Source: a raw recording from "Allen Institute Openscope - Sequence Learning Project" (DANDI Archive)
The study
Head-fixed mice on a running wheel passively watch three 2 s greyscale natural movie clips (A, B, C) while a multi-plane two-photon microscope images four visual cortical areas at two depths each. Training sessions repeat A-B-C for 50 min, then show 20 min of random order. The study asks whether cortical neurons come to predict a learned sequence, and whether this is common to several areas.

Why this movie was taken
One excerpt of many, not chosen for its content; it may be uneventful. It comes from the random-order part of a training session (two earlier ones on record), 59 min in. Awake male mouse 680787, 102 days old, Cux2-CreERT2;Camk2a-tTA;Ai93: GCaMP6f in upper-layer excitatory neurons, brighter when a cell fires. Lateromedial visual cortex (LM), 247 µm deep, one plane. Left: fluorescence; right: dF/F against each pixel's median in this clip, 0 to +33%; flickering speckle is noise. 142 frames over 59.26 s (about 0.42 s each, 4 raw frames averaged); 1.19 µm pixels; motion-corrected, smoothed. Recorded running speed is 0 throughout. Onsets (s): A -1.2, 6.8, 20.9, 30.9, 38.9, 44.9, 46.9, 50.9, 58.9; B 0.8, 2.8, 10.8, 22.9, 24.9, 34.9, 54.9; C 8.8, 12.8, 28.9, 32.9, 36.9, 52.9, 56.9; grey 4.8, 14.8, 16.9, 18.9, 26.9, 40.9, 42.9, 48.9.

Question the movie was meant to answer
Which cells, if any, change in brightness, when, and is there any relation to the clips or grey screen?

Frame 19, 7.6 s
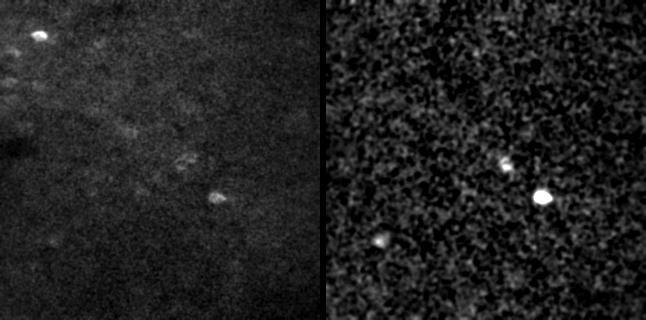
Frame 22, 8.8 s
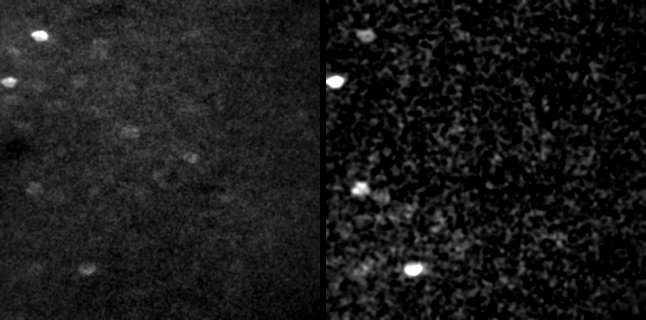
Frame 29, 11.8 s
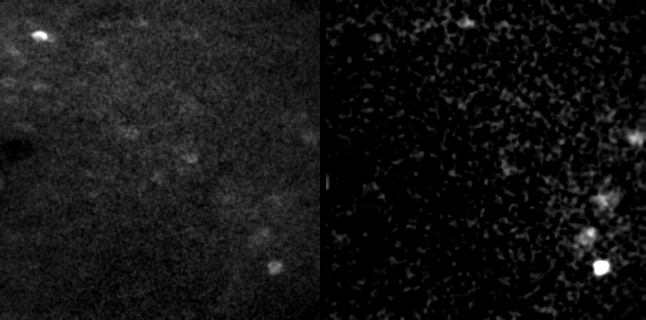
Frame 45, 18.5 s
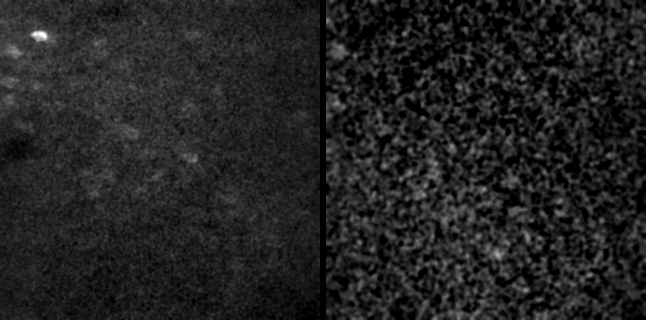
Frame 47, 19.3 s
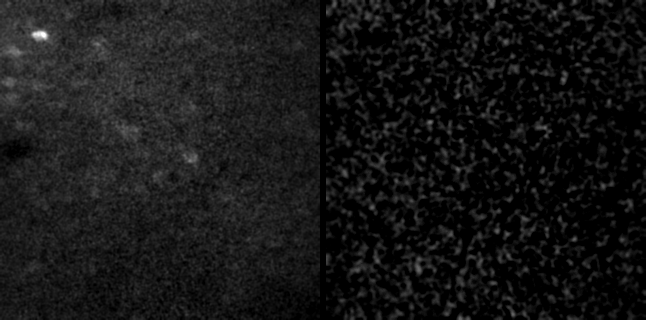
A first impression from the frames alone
One neuron fires when a running clip ends or is replaced, but not when a clip starts from grey. Seen in frames and notes: bursts sit around B-to-grey (5.0 s), A-to-C (8.8, 53.4 s), A-to-B (22.7-23.1 s), B-to-B (25.2 s), C-to-B (34.9 s), B-to-C (37.0, 57.2 s) and C-to-A (38.7 s). No burst is recorded after the five grey-to-clip onsets (6.8, 20.9, 28.9, 44.9, 50.9 s) or the three grey-to-grey slots (16.9, 18.9, 42.9 s). The earlier reading was 'screen changes'; this narrows it to changes that follow a clip. Inference: an offset or replacement response, a response to abrupt frame-to-frame difference, or a cell that needs recent visual drive before it can burst. Trained and untrained clip-to-clip transitions recruit it about equally, so sequence violation is not needed. Numbers are small and more than half of clip endings failed.

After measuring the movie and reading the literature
One neuron often fires when clip B ends
One bright neuron in a mouse's lateromedial visual cortex brightened at 10 of 14 endings of one film clip (B) across two one-minute excerpts six days apart, but it also brightened at 6 of 15 endings of the other two clips in the later excerpt, so its preference for clip B is clear only in the earlier one.

The first reader saw the brightest cell of a lateromedial (LM) field burst when a clip ends or is replaced, but not when a clip starts from grey. Two decisive tests could not be run: the full random block and the clips' pixel content are not available. What follows concerns one cell in two one-minute excerpts.

The bursts are real. Soma and process brighten together, up to 25% over noise of 2%. In the main movie 11 of 22 clip endings and 0 of 8 grey endings give more than 5%. One burst inside a grey-to-A trial and one before a C-to-grey cut were missed, and one clearly begins before its cut. The reader's narrower contrast, clip-to-clip against grey-to-clip, is not significant (p=0.06-0.18).

Another movie shows the same field six days earlier, before recorded A-B-C training, with the mouse running; mean images match at r=0.85. There, 0 of 14 endings of A or C evoke a burst, so the 'any clip' rule fails. What repeats is B: 5 of 7 endings in each movie, 10 of 14 in all. Mean responses at B's end are 9.3% and 9.6%, peaking about 0.2 s after it. After correction for choosing among eight labels, p=0.047 (main) and 0.0007 (earlier), and the result survives removing the largest response, slow drift and clock errors of 0.2 s.

The evidence is uneven. In the main movie B cannot be told from A and C by count (5/7 against 6/15, p=0.18), only by mean (p=0.04). Selectivity for B therefore rests mainly on the earlier movie. B was chosen after seeing the traces. The unsaturated rim is not significant in the main movie (p=0.29, or 0.08 corrected), and whole response profiles do not match significantly across sessions (p=0.10).

Surrounding tissue does not brighten when B ends, and averaging or clipping cannot know which clip was shown. They do blur timing, so late-B content and offset cannot be separated, and short excerpts could exaggerate the effect. Replacement by a clip seemed stronger than by grey (p=0.058, four grey cases). Sequence violation is not needed. Why A and C endings matter only later (training, running state, drift or chance) is untested.

No source paper was found, and the record reports nothing of this. Xia 2021 (PMC8397750) already shows V1 cells with movie-locked episodes precise over weeks and variable in strength. What remains is one LM example whose stable episode falls at a clip's end: a new case of a known kind.

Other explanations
1. Response to the ending of any clip (the reader's reading) as the general rule: about 15%. For: main movie 11/22 clip-ends versus 0/8 grey-ends; A/C-ends exceed grey-ends by 4.6%, p=0.01. Against: same cell, earlier movie, A/C-ends 0/14, difference -2.7%, p=0.99. A change between sessions (training, or running then rest now) could reconcile them; not testable with two excerpts.
2. Chance alignment of a spontaneously bursting cell: about 10%. For: 14 B-ends, post hoc choice, slow active epochs (33-41, 51-59 s). Against: label-corrected p=0.047 and 0.0007; 0/29 shifts in each movie.
3. Image or luminance step at the cut: may contribute; untested, since the clips are not available. Grey-to-clip cuts also change the image yet evoke little at the cut (0/8 grey-ends above 5% in the main movie).
4. Sequence expectation or violation: below 5% as requirement. Present with no earlier A-B-C training on record, and at B-to-A and B-to-B cuts.
5. Motion, z-shift, screen light: below 5%. Ring and whole-field median do not rise at B-end (p=0.82-0.999). The files' averaging (0.42 s frames), smoothing and clipping blur timing and cap amplitude but know nothing of clip identity, so cannot create the B association; choosing two one-minute excerpts could exaggerate it.
6. Needs recent visual drive: weak as a sufficient cause; A and C supply drive but 0/14 endings evoke a burst in the earlier movie.

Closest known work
Nearest: PMC8397750 (Xia 2021), opened, passages read: mouse V1 L2/3 cells respond to repeated movie clips in sparse episodes, precise in time across weeks, variable in rate. Same: a brief movie-time-locked event kept over days, with other events changing. Differs: V1; no clip-ending analysis in the passages read. What is left as new: one LM cell whose kept event sits at a clip's end.
PMC8397766 (2021), opened, passages read: movie response events in V1 grow, decay or stay static across sessions. Could describe the A/C-end events seen only in the later session.
PMC10619982 (Purandare & Mehta 2023), opened, passages read: most LGN, V1 and AM-PM cells have movie-fields, some under 50 ms, intact in immobile or running mice. Differs: no cell followed over days in the passages read.
PMC10849505 (bioRxiv 2024), opened, passages read: after sequence training more V1 cells peak at or just before element transitions. Gratings; cells not tracked. Here the B-end response precedes training.
Offset-response searches: nothing closer by title and opening; none of those opened.

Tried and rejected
- Any clip-end versus grey-end as a rule: holds in part in the main movie, fails in the earlier session.
- B separable from A/C by count in the main movie: no (5/7 versus 6/15, p=0.18).
- Next-stimulus identity: no significant effect.
- Field-wide or neuropil cause: no rise at B-end.
- Unsaturated rim alone, main movie: p=0.29 raw, 0.08 corrected; the 36 brighter never-saturated pixels give p=0.027.
- Other B-end cells: ranked by p, this cell is first of 22 ROIs (main) and joint first of 26 (earlier), but not first by effect in noise units (1.7 versus 3.0; 3.1 versus 4.5). The joint-first cell (x 302, y 212) does not repeat in the main movie.
- Pre-cut firing: no clear mean rise before the frame that straddles the cut in the main movie; slightly raised at -0.3 s in the earlier one (4.6%, 3 frames). 0.42 s frames cannot settle it.
- Full PSTH match: r=0.56, p=0.10.
- Cannot be run: full random block; regression on pixel or luminance change.

